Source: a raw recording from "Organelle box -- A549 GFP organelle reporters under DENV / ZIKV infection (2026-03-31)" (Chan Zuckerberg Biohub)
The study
Live A549 human lung adenocarcinoma cells, each well carrying one GFP-tagged organelle marker, were imaged in 3D every 6 hours on a spinning-disk confocal under Dengue virus infection, Zika virus infection or no infection (two control wells).

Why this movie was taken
It is one uninfected control field (well A6) in the RAB11A set, which has 17 control fields (wells A6, B6), 9 Dengue (C6) and 9 Zika (D6), for comparing the marker across conditions. It was not chosen for what it shows. Left panel: GFP-RAB11A, a marker for recycling endosomes, as the archive's maximum projection, which may not span the cells' whole depth; gamma 0.7, fixed contrast, brightest parts can saturate. Right panel: label-free phase of the same field, one plane. The virtual-stain nucleus and membrane channels are not shown. There are 4 frames, at 0, 6, 12 and 18 h after the first frame; 0.352 µm per pixel. Cells can move, divide or detach unseen between frames. No correction for bleaching, drift or focus was added. Fields of one well may overlap and are not independent replicates.

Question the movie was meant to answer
Without virus, how do the RAB11A signal and the cells' number, shape and arrangement compare from frame to frame over 18 h?

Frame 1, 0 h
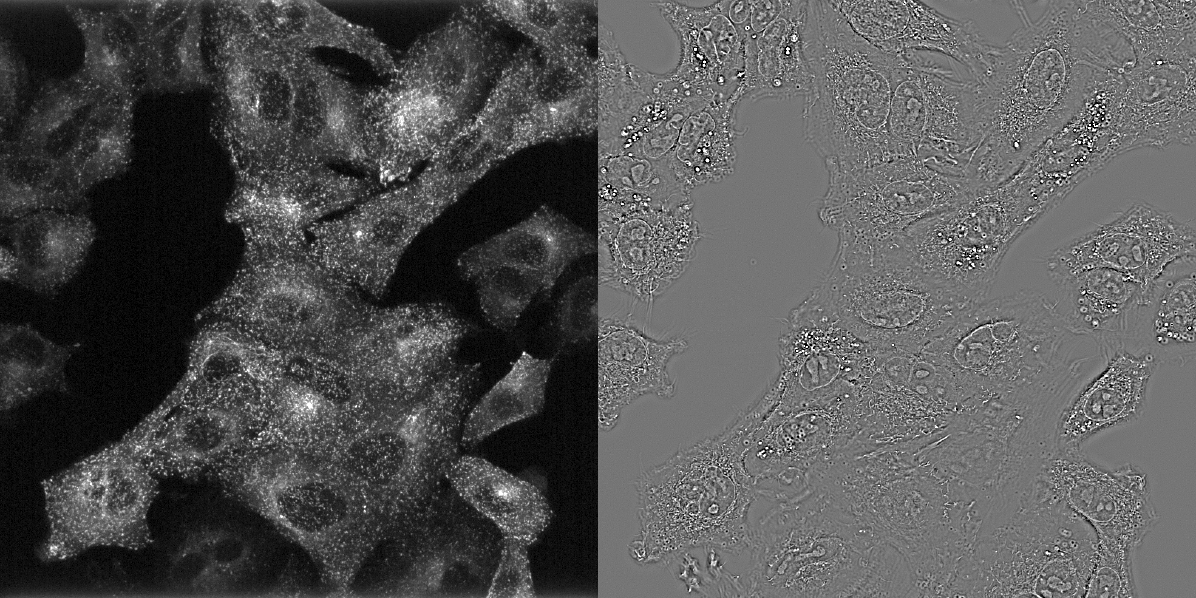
These A549 cells, a lung adenocarcinoma line with alveolar epithelial features, continually internalise plasma membrane and receptors and send much of it back through recycling endosomes. RAB11A is the small GTPase that marks these carriers. From other work, in its GTP-bound form it recruits effectors such as the FIP proteins and myosin Vb, which may hold peripheral endosomes in the cortical actin (PMC2533098), and carriers move on microtubules between a pericentrosomal recycling compartment and the periphery, supplying membrane and receptors to the cell surface. With no virus present, this field shows how the compartment and the cell population behave on their own over 18 h. Six-hour sampling cannot follow vesicles that move within seconds, so only the compartment's overall organisation can be compared.

At the start, the cells are well spread and subconfluent, forming a broad connected sheet beside open substrate, about a fifth of the field, with a few separate neighbours. GFP-RAB11A marks several thousand puncta across the field, reaching out to the cell margins, and several cells also gather it in a bright patch beside the nucleus, probably the pericentrosomal compartment. Around one nucleus it follows curved threads, perhaps tubular endosomes or carriers lined up on microtubules. Nuclei exclude most of the signal. Its level differs between neighbours, probably reflecting unequal expression, though projection depth could contribute. Phase shows intact nuclei with nucleoli, one central cell with a nucleus in two lobes or two touching nuclei, and some cells packed with refractile granules, possibly lipid droplets or lamellar-body-like vesicles.

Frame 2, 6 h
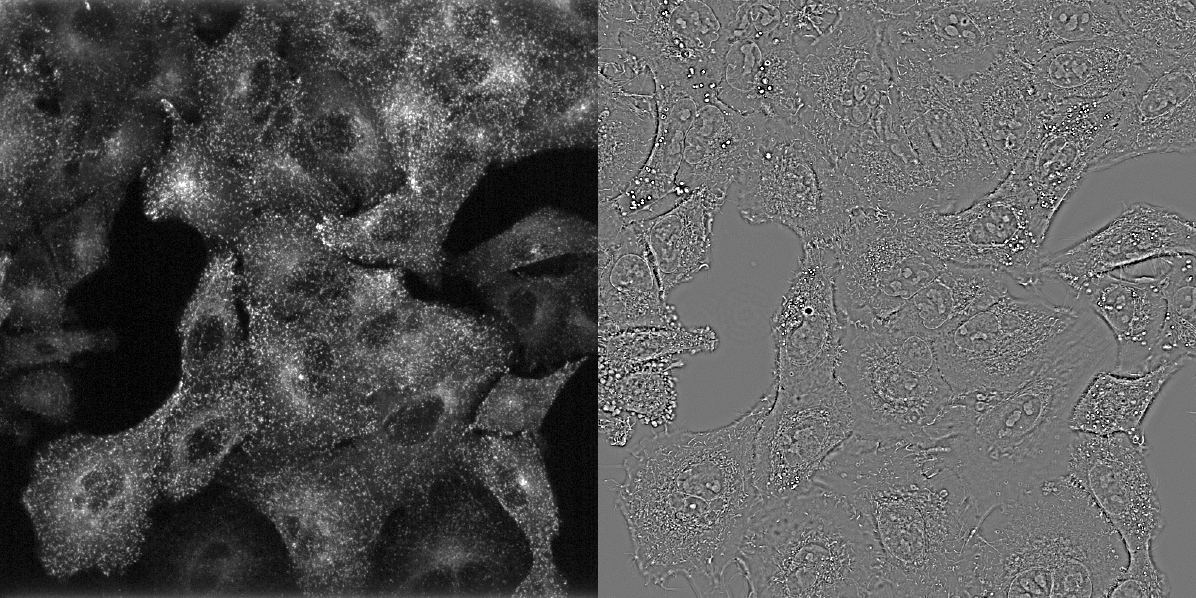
The cells stay motile and are closing open substrate while keeping a dispersed recycling system. Bare substrate falls from about 18% of the field to about 7%. The upper arm of the gap left of the sheet is now filled: the sheet's edge has advanced into it and meets the neighbouring group, while the separate cells on the other side now touch the sheet. Spreading and migration probably account for most of this. Division may contribute: on the gap's far side, where one spread cell lay at 0 h, two compact, blebbing cells abut and one reaches into the gap, as recent daughters might. No rounded mitotic cell is caught, and migration across the field's edges keeps cell number uncertain. Near the lower edge, a broad, weakly expressing cell holds two touching nuclei with a RAB11A patch beside them, so it may be binucleate.

GFP-RAB11A puncta still fill the cytoplasm, and several cells keep a juxtanuclear patch, so the compartment persists as the cells rearrange. The threads seen around one nucleus are fainter, with only short streaks left in what is probably the same granule-rich cell. Puncta crowd at the tip of a tapered cell beside an intercellular slit, while its refractile granules lie mainly across the nucleus; a similar cluster marked another slit at 0 h. This could be membrane delivery to a protrusion or carriers gathered in a retracting end; still frames cannot separate these.

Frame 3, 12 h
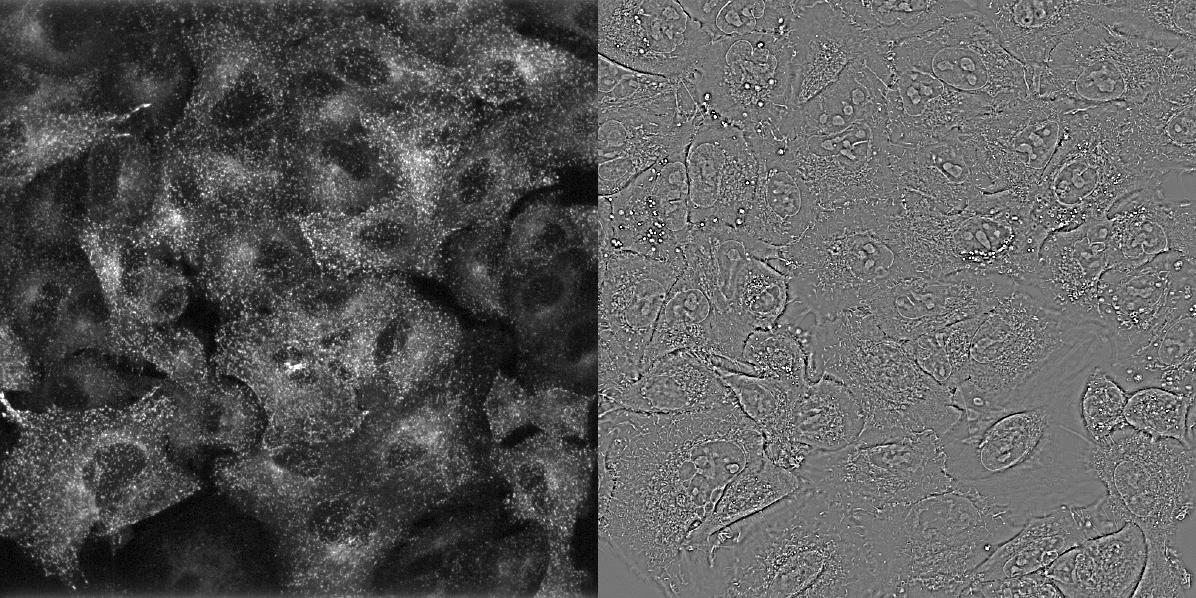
The cells have turned the loose sheet into a nearly continuous layer, leaving less than 1% of the field as bare substrate. The large gap beside the sheet is now filled, mostly by weakly expressing cells from the far side and brighter cells of the sheet. The narrow clefts that remain dark for RAB11A are at least partly spanned by thin, smooth cell margins in phase; the opening on the opposite side has also shrunk. Migration and spreading probably did most of this, but two small, abutting cells in phase, where one compact cell lay at 6 h, could be recent daughters. The broad, weakly expressing cell with two nuclei is also no longer single in outline: its place holds at least two weak cells meeting at a ridge, with small or lobed nuclear profiles. Division of that cell would fit, as would a neighbour moving in. No mitosis is caught, and cells may also have entered the field.

GFP-RAB11A keeps its dispersed puncta and juxtanuclear patches, so crowding has not visibly collapsed the recycling system. The weak and strong expressers intermix, making local brightness partly a matter of which cell moved in. Puncta line two slender cell edges, again fitting either delivery or retraction, and the granule-bearing tapered cell keeps its puncta on the same side of the nucleus as at 6 h. One central cell region has a new, compact bright cluster between two small nuclear shadows. Phase shows no rounded pair and no cell boundary between them, and a two-part nucleus lay close by at 0 and 6 h, so a tightly gathered recycling compartment in a nuclear cleft fits better than a cytokinetic bridge.

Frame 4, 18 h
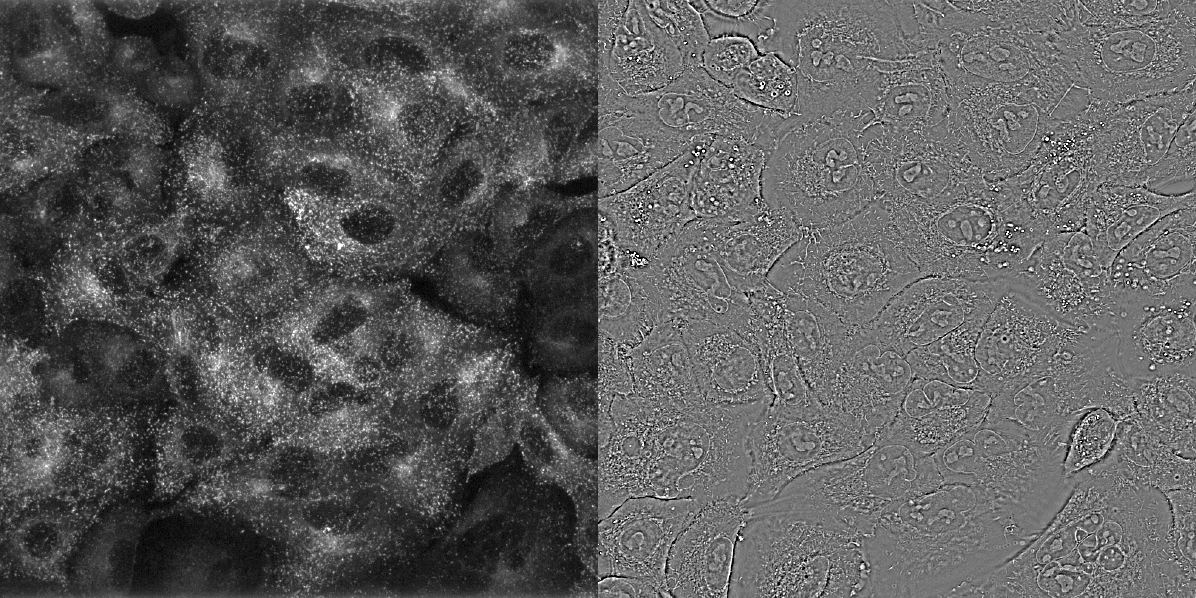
The cells continue to pack into a layer with almost no bare substrate while keeping RAB11A recycling endosomes dispersed. The central sheet extends into the cleft facing the weakly expressing cells, narrowing it by about a quarter in area, probably by spreading and migration. The dim patches along the lower edge contain cells in phase, so they report weak expression, not bare substrate. Of the two small abutting cells at 12 h, only one compact, tapered cell is obvious; its partner may have spread or moved. Another compact pair now abuts near the upper edge, each with a central RAB11A spot, where one weakly expressing cell with a notched nucleus lay at 12 h; recent division would fit. Near the lower edge, the two weak outlines seen at 12 h are replaced by one broad outline enclosing about six nuclear profiles of unequal size. Failed separation could produce this, but so could overlap or rearrangement.

The compact RAB11A cluster is gone. Close to its place a cell has a single, deeply notched nucleus, which supports the earlier reading of two nuclear shadows as lobes of one nucleus and weakens a late-division reading, although the cell's identity is not certain. Beside it, what appears to be the same granule-bearing cell keeps its puncta-rich edge and has about 1.9 times as much RAB11A signal on that side of its nucleus as on the other. Its refractile granules lie mostly opposite, suggesting a separate compartment. The same arrangement at 6, 12 and 18 h suggests polarity sustained for about 12 h, but not its direction of traffic.

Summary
A549 cells return internalised membrane and receptors to their surface through recycling endosomes, which RAB11A marks. In other work, RAB11A carriers travel on microtubules between a pericentrosomal compartment and the periphery. At 0 h the cells formed a subconfluent sheet beside open substrate, with puncta throughout the cytoplasm and bright juxtanuclear patches in several cells. Bare substrate fell from about 18% of the field to 7% at 6 h and under 1% at 12 h, when the cells formed a nearly continuous layer with narrow clefts partly spanned by thin margins. By 18 h they were packed more tightly, and a rough count by eye in phase rose from nearly 40 nuclei to about 55. Migration and spreading probably closed the gaps. Division or entry from outside probably added cells: compact abutting pairs at 6, 12 and 18 h each lay where one cell had been, but no mitosis was caught. Through this rearrangement, puncta stayed dispersed and juxtanuclear patches persisted in some cells. Local arrangements changed: puncta-rich edges appeared at different times and a compact cluster was present only at 12 h, while one cell stayed polarised from 6 to 18 h.

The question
The movie answers this partly. All four frames show the same basic RAB11A organisation, with dispersed puncta, juxtanuclear patches in some cells, largely dark nuclei and unequal expression between neighbours. Signal fills more of the field with time because cells cover more of it: mean signal within the RAB11A-bright area stays within about 2%, and puncta per covered area change by less than about 10%. This gives no evidence for more RAB11A per cell. Two other uninfected fields, one from the same well and one from the second, also fill in over 18 h with a steady signal in labelled areas, although they start sparser. Cell number in the field rises, and the arrangement changes from a gapped sheet at 0 and 6 h to a nearly confluent layer. Many cells become more closely bounded by neighbours, although shapes stay varied. Division and immigration cannot be separated, and three fields cannot represent all controls.

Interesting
1. At 12 h a compact RAB11A cluster lay between two small nuclear shadows and was gone by 18 h. No cell boundary separated the shadows, and two-part or notched nuclei lay close by at 0, 6 and 18 h, so a tight recycling compartment in the cleft of a lobed nucleus is the better reading. A late cytokinetic bridge, where RAB11 and FIP3 gather in other cells (PMC3310825), is less likely. Confidence is low. Imaging every few minutes with tubulin, centrosome and midbody markers would distinguish them.

2. At 6, 12 and 18 h what appears to be one cell concentrated RAB11A on one side of its nucleus, 1.6 to 1.9 times the other side, beside a puncta-rich edge, while refractile granules lay mostly opposite. That this reflects sustained polarity is moderately likely. The recycling effector RCP supports A549 motility (PMC5739595), so a link to migration is plausible. Centrosome and lipid-droplet or lysosome markers, with fast tracking and transferrin-recycling assays, would test its basis and direction.

3. A broad, weakly expressing cell near the lower edge held two touching nuclei at 6 h; its place held at least two weak cells at 12 h and one outline with about six unequal nuclear profiles at 18 h. A binucleate cell may have divided abnormally and failed to separate, as seen when bridges regress in asbestos-treated bronchial cells (PMC5355243), or neighbours may overlap. Confidence is low. DNA and membrane staining in 3D, with lineage tracking, would decide.

